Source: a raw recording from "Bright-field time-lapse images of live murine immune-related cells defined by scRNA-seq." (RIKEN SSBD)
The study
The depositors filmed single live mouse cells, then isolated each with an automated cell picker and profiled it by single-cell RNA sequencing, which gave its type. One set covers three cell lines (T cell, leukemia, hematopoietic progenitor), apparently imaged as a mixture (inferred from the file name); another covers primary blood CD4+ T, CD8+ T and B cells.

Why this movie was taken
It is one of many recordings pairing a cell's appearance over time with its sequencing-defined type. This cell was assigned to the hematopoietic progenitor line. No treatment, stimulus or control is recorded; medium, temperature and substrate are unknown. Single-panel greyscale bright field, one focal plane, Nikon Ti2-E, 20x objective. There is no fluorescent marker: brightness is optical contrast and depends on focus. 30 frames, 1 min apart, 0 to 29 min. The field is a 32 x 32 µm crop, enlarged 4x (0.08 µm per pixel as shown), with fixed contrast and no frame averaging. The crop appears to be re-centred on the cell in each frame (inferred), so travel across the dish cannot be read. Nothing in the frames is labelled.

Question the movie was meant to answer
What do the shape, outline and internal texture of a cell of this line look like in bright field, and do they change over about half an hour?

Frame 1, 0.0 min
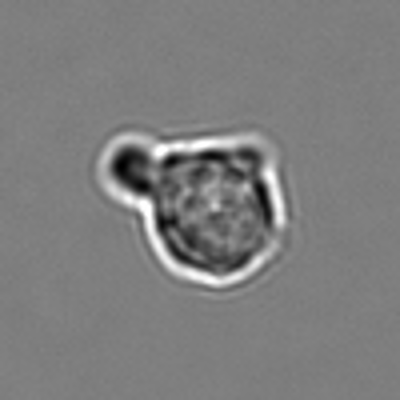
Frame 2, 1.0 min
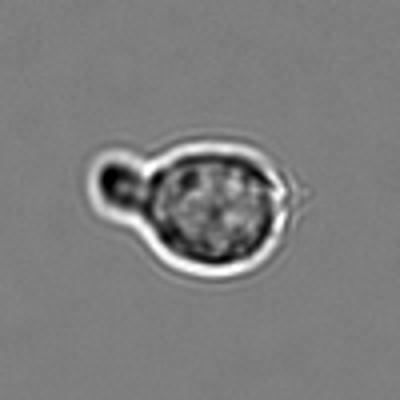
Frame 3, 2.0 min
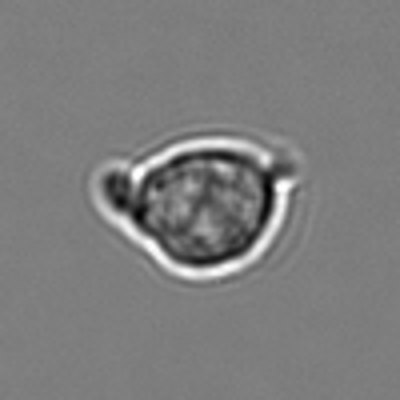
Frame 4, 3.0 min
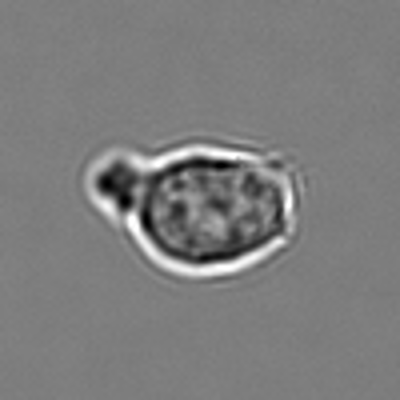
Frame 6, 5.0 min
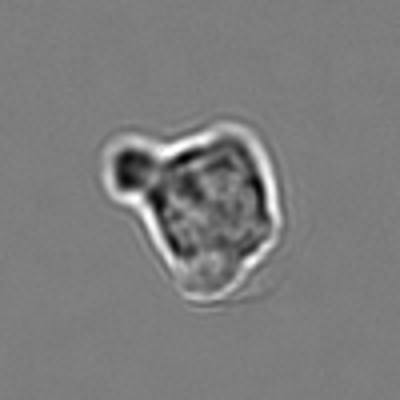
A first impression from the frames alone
The body may switch between lying along and lying across the knob axis about every 4 minutes. Seen by eye: the granular body is widest across the knob axis, or most compact, near 0, 5, 9, 13-14, 18, 22 and 25-26 min. Between these times it is elongated or oval along the axis (3-4, 7-8, 10-11, 15-16, 20-21, 23 and 27 min). The spacing is roughly 3.5-5 min. The notes record alternating rounding and elongation but no regular interval, and they do not separate compact states from transverse ones. Inference: a slow contractility or polarity oscillator could cycle the cell between front-led extension and sideways spreading. Caveats: the series was picked after viewing, 13-14 and 25-26 min are round or triangular rather than truly transverse, 28 min (bent to one side) breaks the pattern, rolling changes the outline, and 1 min sampling could alias a faster rhythm.

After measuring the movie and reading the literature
Cell's lengthening and rounding may repeat every 4 minutes
One crawling mouse blood-progenitor cell (1 of 6 cells examined) alternately lengthened and rounded up roughly every four minutes, but whether this beats chance depends on how blurred late frames are outlined, and a similar five-minute rhythm is already reported for human blood stem cells.

The decisive tests cannot be run on this dataset: filming every few seconds, a myosin or RhoA reporter, and ROCK inhibition. The repeat test came out negative: 0 of 5 other movies show the rhythm. What follows concerns 1 cell.

The cell looks like a crawling leukocyte. A small dark knob stays on its left while thin lobes come and go on the opposite side. The knob is probably a uropod, the tail of a polarised cell, but that is inferred from shape. The question was whether the granular body switches, about every four minutes, between lying along and lying across the line through the knob.

The shape changes are seen. The body goes from clearly elongated along the axis to nearly round within a minute or two. Clearly crosswise shapes occur in only 3 of 30 frames (9, 18, 22 min), and the proposed trough at 13-14 min is absent. 'Elongated versus compact' fits better than 'along versus across'.

The timing is insecure. When the blurred late frames are outlined by hand, the 4.26 min component has a chance probability of 0.15; one frame, 24 min, makes most of the difference. Earlier hand-supplemented versions gave 0.30 and 0.11, and 0.63 and 0.50 without frame 22 min. Neither half is significant alone. On the other side, 36 automatic segmentations of this film agree on 4.26-4.35 min, with median probability 0.009, and a rhythm fitted to one half predicts the other. Dropping the six hard frames leaves 0.016, and allowing for five shape measures gives 0.033. The pattern was picked after viewing, which these figures do not correct.

Image handling could contribute. The depositors' re-centring removes travel but should not change shape. Blur, rolling and double edges do affect outlines late in the film. One frame a minute means that rhythms of 78, 49 or 34 s would look the same. No frames were averaged.

The nearest paper opened describes human haematopoietic stem cells as deforming periodically, with a period near 5 min. Mouse T cells in collagen alternate front-widening and streamlining about every 100 s. What would be new is only the mouse progenitor line and the reference to the knob axis.

The simplest account is extension and retraction of a polarised crawling cell, with somewhat less than even odds that its regularity exceeds chance. The proposed contractility oscillator is untested. The record reports no rhythm. Filming several such cells every 2-5 s would settle period and aliasing.

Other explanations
1. Irregular extension and retraction that looks regular by chance. For: post-hoc choice, hand-outline p = 0.15, neither half significant alone, no repeat. Against: automatic p about 0.01 and cross-half prediction. About 55%.
2. Faster rhythm aliased by 1 min sampling: 78, 49 or 34 s would also appear as 4.26 min. For: mouse CD8+ T cells cycle every approx. 100 s, with run-mode power at 0.005-0.01 Hz. Against: exactly 100 s would alias to 2.5 min. This film cannot separate the two. About 15%.
3. Real 4-5 min deformation rhythm, as reported for human HSC. For: near period, related cell class. Against: 1 cell, 0 of 5 others. About 20%.
4. Focus, rolling, or outline artefact creating the rhythm. For: late frames have double edges and frame 24 min decides significance. Against: dropping the six hard frames leaves p = 0.016; area shows no rhythm, p = 0.87. About 10%.

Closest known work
Nearest: PMC6045678 (opened). Human haematopoietic stem cells on SDF1a membranes, phase contrast every 40 s for 1 h; says they predominantly undergo periodic deformation and uses a 5 min period said to match that seen in Burk et al. 2015 (not opened). Same: cell class, low-order deformation, near period. Differs: human primary cells, defined surface, no uropod axis. Left as new, if real: a mouse progenitor line and measurement against the knob axis, in 1 cell.
PMC9090490 (opened): mouse CD8+ T cells in collagen, 2-5 s sampling; front-widening with uropod retraction alternates with forward extension every approx. 100 s. Differs: cell type, 3D gel, shorter period.
PMC5789976 (opened): power spectra of HSPC deformation; no period in the passages read.
PMC8666840 (opened): Dictyostelium amoeboid area changes, median pseudoperiod 2.0 min. Differs: organism, measure.
PMC3212573 (opened): Dictyostelium pseudopod cycle; tail-attached cells wave left and right. Differs: organism, no 4 min rhythm in the passages read.

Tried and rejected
Whole-cell mask that included the knob. Strict threshold that failed at 22, 24, 27 and 28 min; looser thresholds and hand ellipses were used instead. Spacing of lows as a test, since noise gives similar spacing. Body area: no rhythm. Other movies: no peak near 4.26 min passes; plate14_58 has one component at 4.35 min with p = 0.42, and plate12_34 has a slow one at 8.7 min with p = 0.003, which is a different period.
Not run or not runnable: faster sampling, myosin or RhoA reporter, ROCK inhibition (no such data); blind second annotator for hand outlines; cross-half test with both halves shuffled. Burk 2015 could not be searched.

